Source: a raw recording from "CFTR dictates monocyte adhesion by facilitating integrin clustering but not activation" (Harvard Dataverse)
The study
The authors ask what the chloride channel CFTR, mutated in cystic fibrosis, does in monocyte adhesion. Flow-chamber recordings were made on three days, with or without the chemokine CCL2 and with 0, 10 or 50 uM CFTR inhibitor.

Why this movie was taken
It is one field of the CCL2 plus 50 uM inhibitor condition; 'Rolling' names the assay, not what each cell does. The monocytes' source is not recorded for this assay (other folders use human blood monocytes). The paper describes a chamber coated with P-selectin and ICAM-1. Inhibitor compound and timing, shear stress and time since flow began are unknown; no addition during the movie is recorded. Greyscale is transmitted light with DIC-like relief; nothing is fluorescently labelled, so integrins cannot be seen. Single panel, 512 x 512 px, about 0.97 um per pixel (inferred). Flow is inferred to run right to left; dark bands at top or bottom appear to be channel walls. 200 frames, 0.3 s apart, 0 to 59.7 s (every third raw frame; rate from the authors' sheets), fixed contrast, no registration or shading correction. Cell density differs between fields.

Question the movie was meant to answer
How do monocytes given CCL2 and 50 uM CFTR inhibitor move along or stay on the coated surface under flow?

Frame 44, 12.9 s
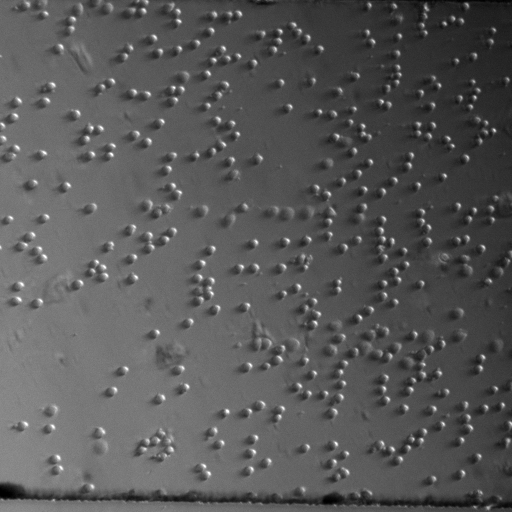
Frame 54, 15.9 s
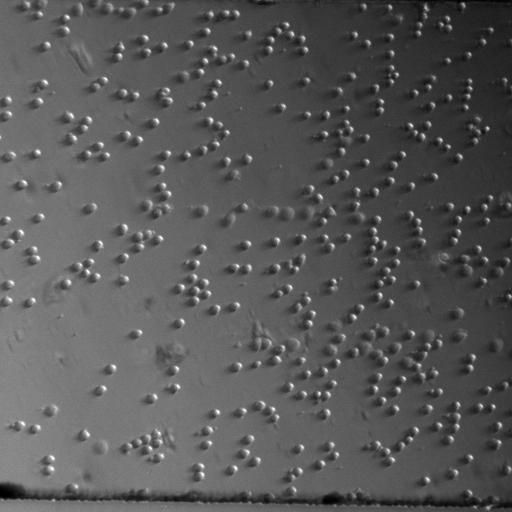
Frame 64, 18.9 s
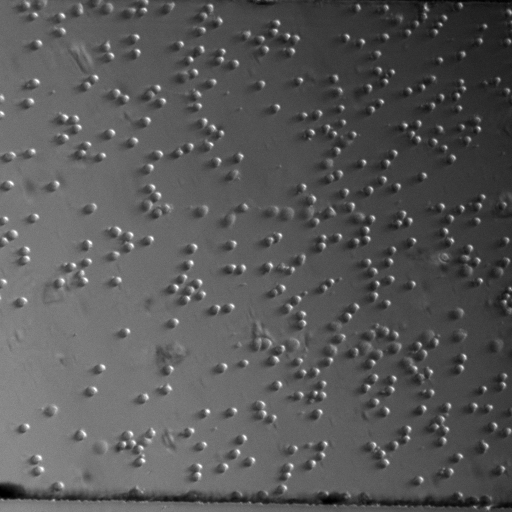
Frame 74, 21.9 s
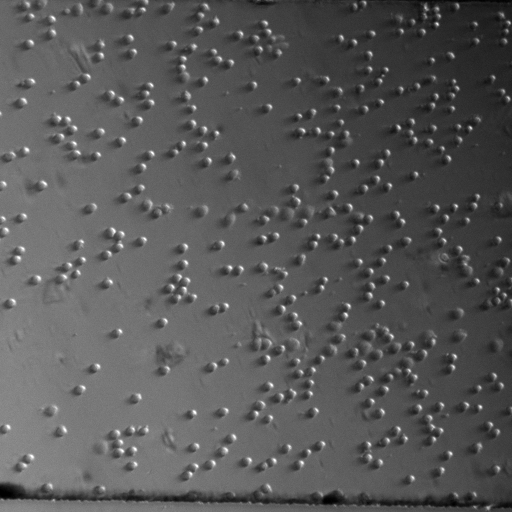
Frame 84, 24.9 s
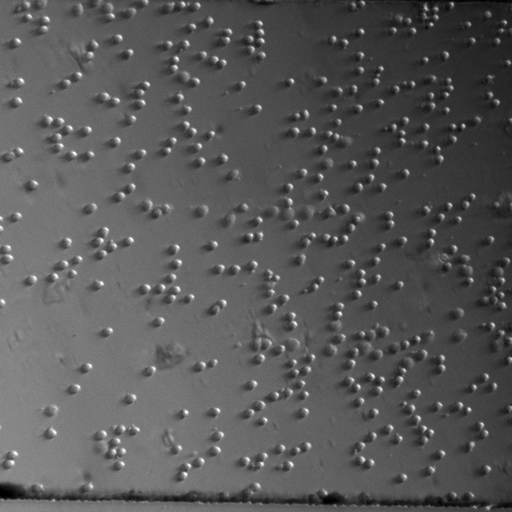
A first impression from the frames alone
Three rolling monocytes stay in register for about 45 s and regain formation after one slips. Read from the close-ups, three compact cells roll roughly 150 µm from 12.9 to 57.9 s, yet they end with nearly the same mutual offsets they began with. At about 21 s the cell nearest the fixed cluster slips some 15-20 µm ahead (note 7). It then rolls more slowly, at about 2 µm/s against 3-3.5 µm/s for its partners, and by about 30.6 s the file is level again. A fourth cell that began at the top of the same file rolls more slowly and is nearly 30 µm behind by 42.6 s. Speeds of 1-5 µm/s would be expected to scatter neighbours by tens of µm in this time. Two of the three are close to touching, while the third sits about a cell diameter away, so simple sticking does not cover the whole group. Possible causes are hydrodynamic coupling, unseen membrane tethers between cells, a coating band that sets a shared pace, or chance among hundreds of cells.

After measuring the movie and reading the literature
Three cells rolling together: probably chance
Three neighbouring monocytes really do roll together for 45 seconds and line up again after one jumps ahead, but close neighbours in the same movie generally drift apart about as fast as distant ones, so this single trio is probably a coincidence picked out of a crowd.

Not testable here: tethers (no label), the jump at full frame rate, and any cause. One measurement goes against my reading: a near triple as fast and as tight as this one appeared in only 2% of shuffles, although that criterion was set after seeing the trio.

Monocytes roll slowly from right to left in this field, hundreds at a time. The first reader saw three neighbours roll about 150 um together, one slipping ahead and then coming back into line. That is correct for this one trio. The cells moved 158.4, 159.1 and 157.4 px in 45 s, and their offsets at the two ends differ by less than 2 px. The slip is a jump of about 18 um within one 0.3 s step, just after the cell touched a stationary cluster. That the contact or a bond had held it back is inferred. It drew level by about 31 s, then fell 12 px behind, then returned: it wandered both ways. A fourth cell fell steadily behind.

Does being neighbours matter? The first reader's test was that near pairs should separate more slowly than distant, speed-matched pairs. In the main movie they do not clearly do so: 7.2 um in 15 s (95% interval 5.1-10.0, n=238) against 8.3 um; without matching, 10.5 against 10.8 um. After slips, the leader lost its lead in 25 of 147 near pairings (17%) and in 15% of far ones. Two of 244 near triples stayed within 4 px, where 1.5 were expected, and shuffling produces at least one in 73% of trials. Step-by-step speeds of cells 13-25 px apart are uncorrelated, and identical motion planted in a tenth of pairs would have shown. Average speed in the trio's lane matches other lanes at the same position.

Four of five other movies had enough pairs, and none shows slower separation of neighbours. Near contact, at 6-13 px, which includes the gap between two of the trio, a weak correlation remains: 0.045+-0.023 here and 0.154+-0.044 in one no-CCL2 field. So weak contact coupling is not excluded.

The best reading is chance selection from a crowd (about 85%). 'Not real' refers to the implied cohesion; the event itself happened. The source paper could not be opened and the record does not mention the subject. The nearest paper opened, PMC4928115, reports jumps of rolling neutrophils when tethers break. Nothing new is established.

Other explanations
1. Hydrodynamic or contact coupling, about 5%. Against: no gap dependence of separation, no extra regaining, no correlation at 13-25 px. For: weak near-contact correlation, about 2 SD in main and 3.5 SD in other3, at the B-C gap. Weak coupling is not excluded.
2. Membrane tethers or adhesion between the cells, about 4%. None visible; C moved freely from 14 px ahead of B to 12 px behind, so no rigid link. A compliant link in this one trio cannot be tested without a label.
3. Local coating setting a shared fast pace, about 5%. For: all three were fast (point a). Against: rolling in the lane averaged 2.76 um/s (SD 0.76, 15 cells) and at the same x elsewhere 2.75 (SD 0.82, 137 cells). That lane includes the trio and very slow cells (0.04-0.65 um/s), so it is a coarse test.
4. Identity swap, about 1%: not seen in close-ups; untestable at the raw rate here.
5. Active slowing after a slip: not supported. Post/pre speed median 1.10 after 131 slips with a rolling neighbour and 1.09 after 43 without; fraction below 0.8 was 23% in both. In main alone it was 26% (61 slips) against 22% (9), a slight difference the other way on few cases.

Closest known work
Nearest opened: PMC4928115 (passages on jumps). Same: a rolling cell on P-selectin jumps forward suddenly, there after a load-bearing tether breaks (22 events analysed). Differs: membrane-labelled mouse neutrophils at 10 dyn/cm2, and the passages read do not treat neighbours keeping formation. No tether is visible here, so the same cause is not shown.
Opened for context: PMC13685610, integrin clustering and actin; no neighbour motion in the passages read.
Not opened, abstract openings only: PMC3281875 (local shear around adherent cells); PMC5663538 (rolling persistence on selectins).
From memory, not tested: multiparticle adhesive-dynamics work on hydrodynamic interaction of rolling cells; searches did not return it.
Left as new: nothing established.

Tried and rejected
Drift and repeated frames: none. Identity swap: not seen. Shared lane speed: no difference in means. Post-slip slowing: none.
Apparent neighbour coupling in other3 and other6 (0.092 and 0.222 at 13-18 px): the most rigid pairs are a faint second detection 14-18 px downstream of single cells, optical ghost or cell material, not determined. Removing 45 and 82 such detections cut it to 0.055+-0.040 and 0.070+-0.041; only 2 were removed in main. They show that the test detects partners moving as one. The smaller separations in those fields in a check include these detections; a check repeats the 15 s test without them: near 8.1 against far 7.9 um (other3), 8.3 against 9.2 (other6).
Residual 0.154+-0.044 at 6-13 px in other3 was not pursued; it may be real contact coupling or imperfect detection.
Correction to my first draft: it said this near-contact result did not concern the trio. It does, since B and C start about 10 px apart.
Limits: the 45 s tests need unbroken tracks; a check windows overlap, so a check counts are preferred.

